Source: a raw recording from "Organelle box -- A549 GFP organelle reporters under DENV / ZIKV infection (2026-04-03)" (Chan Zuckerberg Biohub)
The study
Live A549 human lung adenocarcinoma cells, each well carrying one GFP-tagged organelle marker, were imaged in 3D every 6 hours on a spinning-disk confocal, in two uninfected replicate wells, one dengue-infected and one Zika-infected condition. The collection allows organelles to be compared between these conditions.

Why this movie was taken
It is one of 14 uninfected control fields for this marker (wells A5 and B5); this one is from well A5. Nobody chose it for what it shows. Left: GFP-tagged GOLGA2, a Golgi apparatus marker, as the archive's maximum projection, which may not span the cells' whole depth; it is reduced in size, shown at gamma 0.7 with fixed contrast, and the brightest parts can saturate. Right: label-free phase of the same field, one plane, reconstructed from brightfield. Scale 0.352 µm per pixel. There are only 4 frames, at 0, 6, 12 and 18 h after the first; filming began a few hours after virus was added to the infected wells. Cells can move, divide or detach unseen between frames. No bleaching, drift or focus correction was added. No channel reports infection, and predicted nucleus and membrane channels are not shown.

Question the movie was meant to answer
How do the Golgi marker and the cells look over 18 h without virus, as a baseline for the infected wells?

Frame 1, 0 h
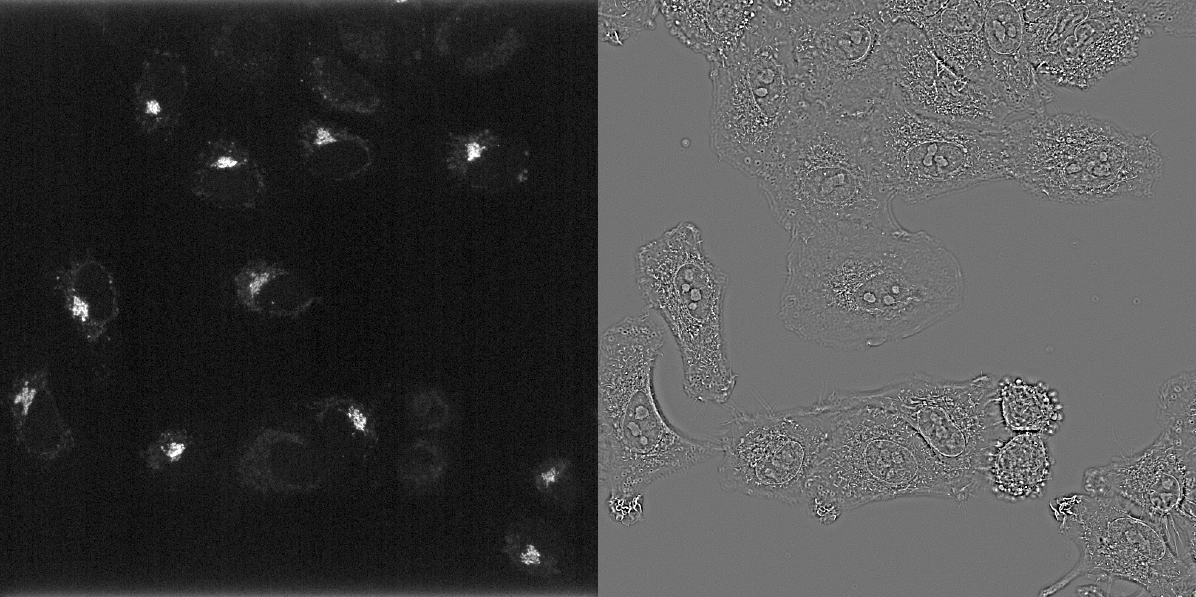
These A549 lung carcinoma cells carry GFP on GOLGA2 (GM130), a matrix protein on the cytoplasmic face of the cis-Golgi. From other work, GM130 helps tether vesicles arriving from the ER and link stacks into a ribbon, which dynein gathers along microtubules near the centrosome; in mitosis the ribbon is dismantled and then rebuilt in the daughters. Flaviviruses replicate on ER membranes and mature through the Golgi, so this uninfected field shows how much Golgi shape varies without virus.

Most labelled interphase cells now hold one compact ribbon against the nucleus. In the close-up it resolves into knotted bright elements, tight in some cells and looser in the broad, spread cell, with a few outlying puncta that are probably ER-exit intermediates or small Golgi elements. The faint perinuclear haze could be unbound GOLGA2, ER-associated protein or autofluorescence. Several well-spread cells show only this haze, so they probably express little or no tag rather than having lost their Golgi.

The cells form subconfluent, flat islands with clear nucleoli. Two adjoining rounded, blebbed cells have dim, diffuse signal and no ribbon. They may be daughters finishing division, but stressed or weakly expressing cells would look similar; the next frame may help decide.

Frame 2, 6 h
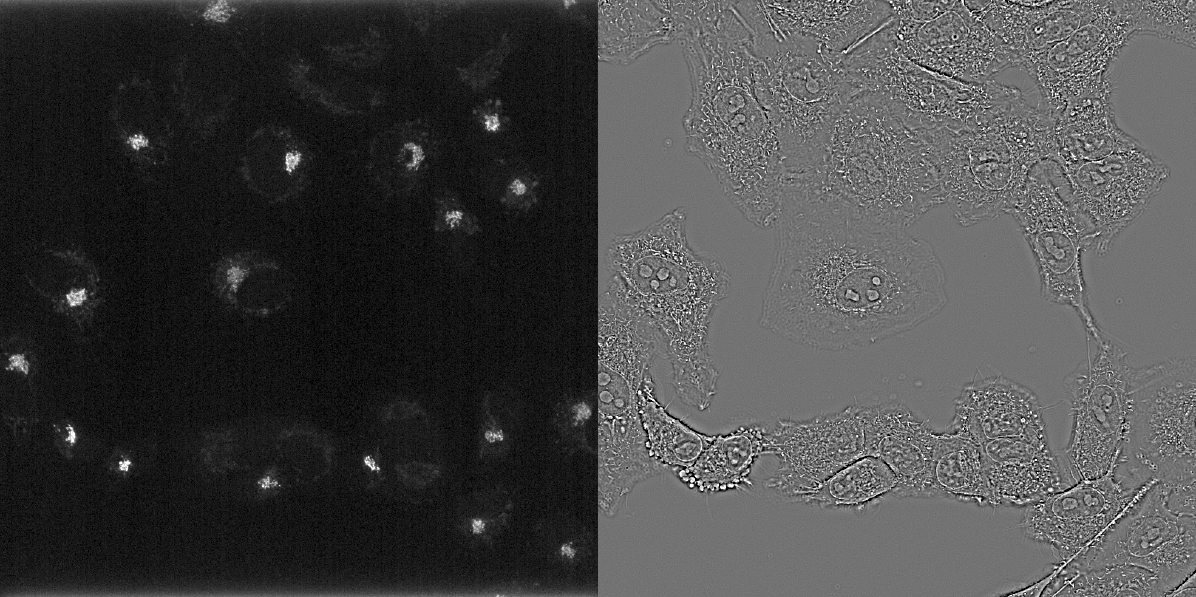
The cells have divided and spread, and nearly every labelled cell again holds one juxtanuclear ribbon, with ribbons rising from about eleven to eighteen in the field. In the lower island, one flat haze-only cell has become two. Where two labelled cells stood, four small ones each carry a compact Golgi, the two at the far end still blebbed. At the free tip of the upper island, two adjoining labelled cells probably descend from the single one there before. Mitosis fell between frames, and migration into the field could supply some of the others.

The two rounded, blebbed cells have probably become the haze-only pair now flattened at the same end of the lower island, with clear nuclei and nucleoli. That favours daughters re-spreading after division over dying cells. In other cells Golgi elements reform during cytokinesis (PMC5879097), so weak tagging explains their missing ribbon better than mitotic dispersal.

The broad, spread cell stayed put and kept its Golgi on the same side of the nucleus, gathered from an arc into a rounder clump. It dimmed, but ribbons across the field lost about a fifth of their brightness, so this need not be its own loss of GM130. Another cell's ribbon curves into a C. Such reshaping therefore occurs without virus.

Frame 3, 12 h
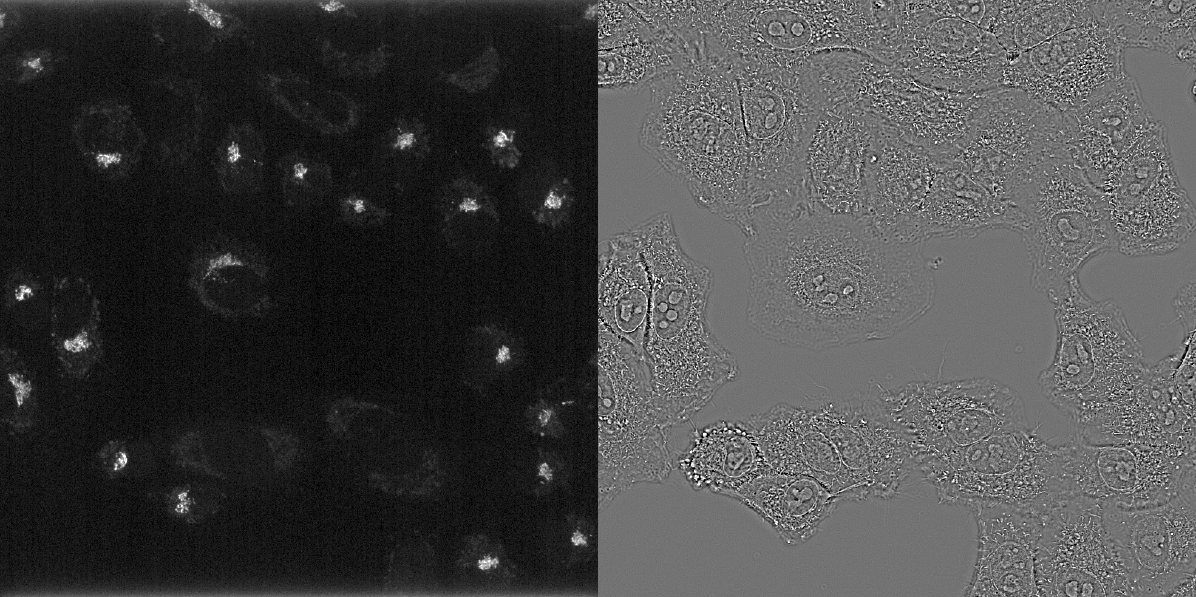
The culture keeps filling in, and the Golgi stays a single juxtanuclear ribbon per labelled cell as ribbons rise from about eighteen to twenty-three. Where two large labelled cells, including the one with the C-shaped ribbon, sat between the broad cell and the tip of the upper island, four narrower cells now each carry a compact ribbon. Both have probably divided and rebuilt their Golgi, although mitosis itself fell between frames and neighbours could have moved in. Cells now meet where a thin process linked the upper and lower islands.

The broad cell's ribbon has opened again from a clump into a crescent about 11 µm long along the nuclear edge, with puncta trailing from one end. Its arc-to-clump-to-arc history suggests reversible remodelling, probably as microtubules, centrosome and nucleus shift, rather than progressive fragmentation.

Of the four small labelled cells along the lower island, only two now lie at its far end, and the others cannot be followed across the gap between frames. One is flat; the other is heavily blebbed yet keeps its compact Golgi. If it is one of the cells blebbed earlier, it is spreading slowly after division or is stressed. The neighbouring haze-only pairs have flattened fully and still lack ribbons.

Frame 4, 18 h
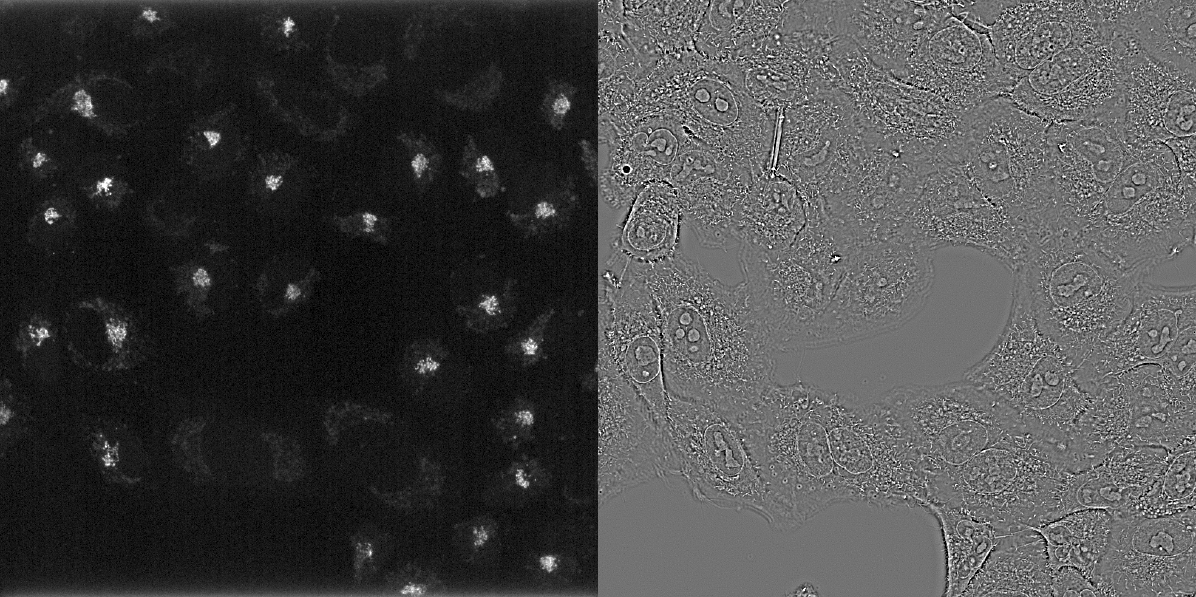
The cells have spread over most of the remaining space, and the Golgi stays a single juxtanuclear ribbon per labelled cell as ribbons rise from about twenty-three to twenty-nine. The broad cell has probably divided: two cells now share its outline, each with a nucleus and a compact ribbon. GM130 would have dispersed and reassembled between frames, though a neighbour moving in is not excluded.

The cell with four nucleoli bordering the gap has spread into it, and its ribbon has moved from one end of the nucleus to the gap-facing side, becoming rounder at much the same size. The nucleoli show that the nucleus turned about 37° in the same sense, while the ribbon's bearing from the nucleus changed by nearly 90°. Nuclear rotation alone therefore does not account for the move. In wound assays, Golgi and centrosome often turn toward the free edge (PMC8834581); that may be happening here. The islands have now joined around the shrinking gap.

Where two small labelled cells sat at the far end of the lower island, one flattened, unblebbed cell remains. If it is the blebbed cell, it recovered; the other's fate is unseen. A rounded labelled cell in the upper island, close to the four-nucleoli cell, keeps a compact ribbon. The haze-only pairs still lack ribbons, further supporting weak tagging.

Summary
GOLGA2 (GM130) marks the cis-Golgi. From other work, dynein gathers its stacks into a ribbon near the centrosome, and mitosis takes the ribbon apart and rebuilds it in each daughter. At 0 h, about eleven cells held a ribbon beside the nucleus, while others showed only faint haze. Ribbons then numbered about eighteen (6 h), twenty-three (12 h) and twenty-nine (18 h), as cells spread from roughly 58% to 87% of the field. That 2.6-fold rise exceeds the 1.7-fold expected from a reported A549 doubling time of 23.6 h (PMC7781920), and three other control fields rose only 1.1- to 1.5-fold, so cells entering the field probably contributed alongside division. Probable divisions include several in both islands by 6 h, two neighbouring labelled cells that became four by 12 h, and the broad cell by 18 h. The broad cell's Golgi went from arc to rounder clump to crescent before two ribbon-bearing cells held its site. The rounded, blebbed pair at 0 h had probably re-spread by 6 h without a visible ribbon. The islands drew together and joined around a shrinking gap by 18 h. Mitotic dispersal and reassembly were never seen directly in this field.

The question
The movie answers it partly. All four frames show the baseline: nearly every clearly labelled cell keeps one juxtanuclear ribbon, while the cells spread, increase in number and keep distinct nuclei and nucleoli. Ribbons vary from tight knots to arcs, a C shape (6 h) and looser clusters (18 h), sometimes with nearby puncta, so modest loosening alone would not indicate infection. Scattered bright puncta need care too: in another control field an apparently metaphase cell shows them without virus. Blebbing (0, 6 and 12 h) and absent ribbons also occur without virus. One field and six-hour gaps cannot give rates of division or death. Ribbons dimmed by about a fifth between 0 and 6 h, and other control fields also dimmed, so bleaching, focus or expression could be responsible. Saturation and a depth-limited projection further restrict Golgi measurements. Effects of virus need the infected wells.

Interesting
1. Lack of label may be inherited. Haze-only cells sit in neighbouring pairs; one such cell in the lower island at 0 h probably became two by 6 h, still ribbonless at 18 h. Their haze is as bright as that in ribbon-bearing cells, so it is probably mostly autofluorescence or background rather than dispersed tag. Silenced or lost tag is likeliest, but an altered Golgi is possible. Moderately sure; stain endogenous GM130 and a trans-Golgi marker, and genotype sorted cells.

2. The Golgi may turn toward open space. The gap-bordering cell with four nucleoli moved its ribbon from one end of the nucleus to the gap-facing side between 12 and 18 h while spreading. Its nucleus turned only about 37°, against nearly 90° for the ribbon, so nuclear rotation explains part of the move at most. This could direct secretion toward the advancing edge. Low confidence from one cell; image centrosome and Golgi every few minutes, with and without Cdc42 inhibition.

3. The broad cell's crescent at 12 h, before its probable division, might be the ribbon unlinking that is known in G2 (PMC10941482). It was also arc-shaped at 0 h, so cell spreading explains it equally well. Low confidence; combine a FUCCI cell-cycle reporter with photobleaching to test ribbon continuity.

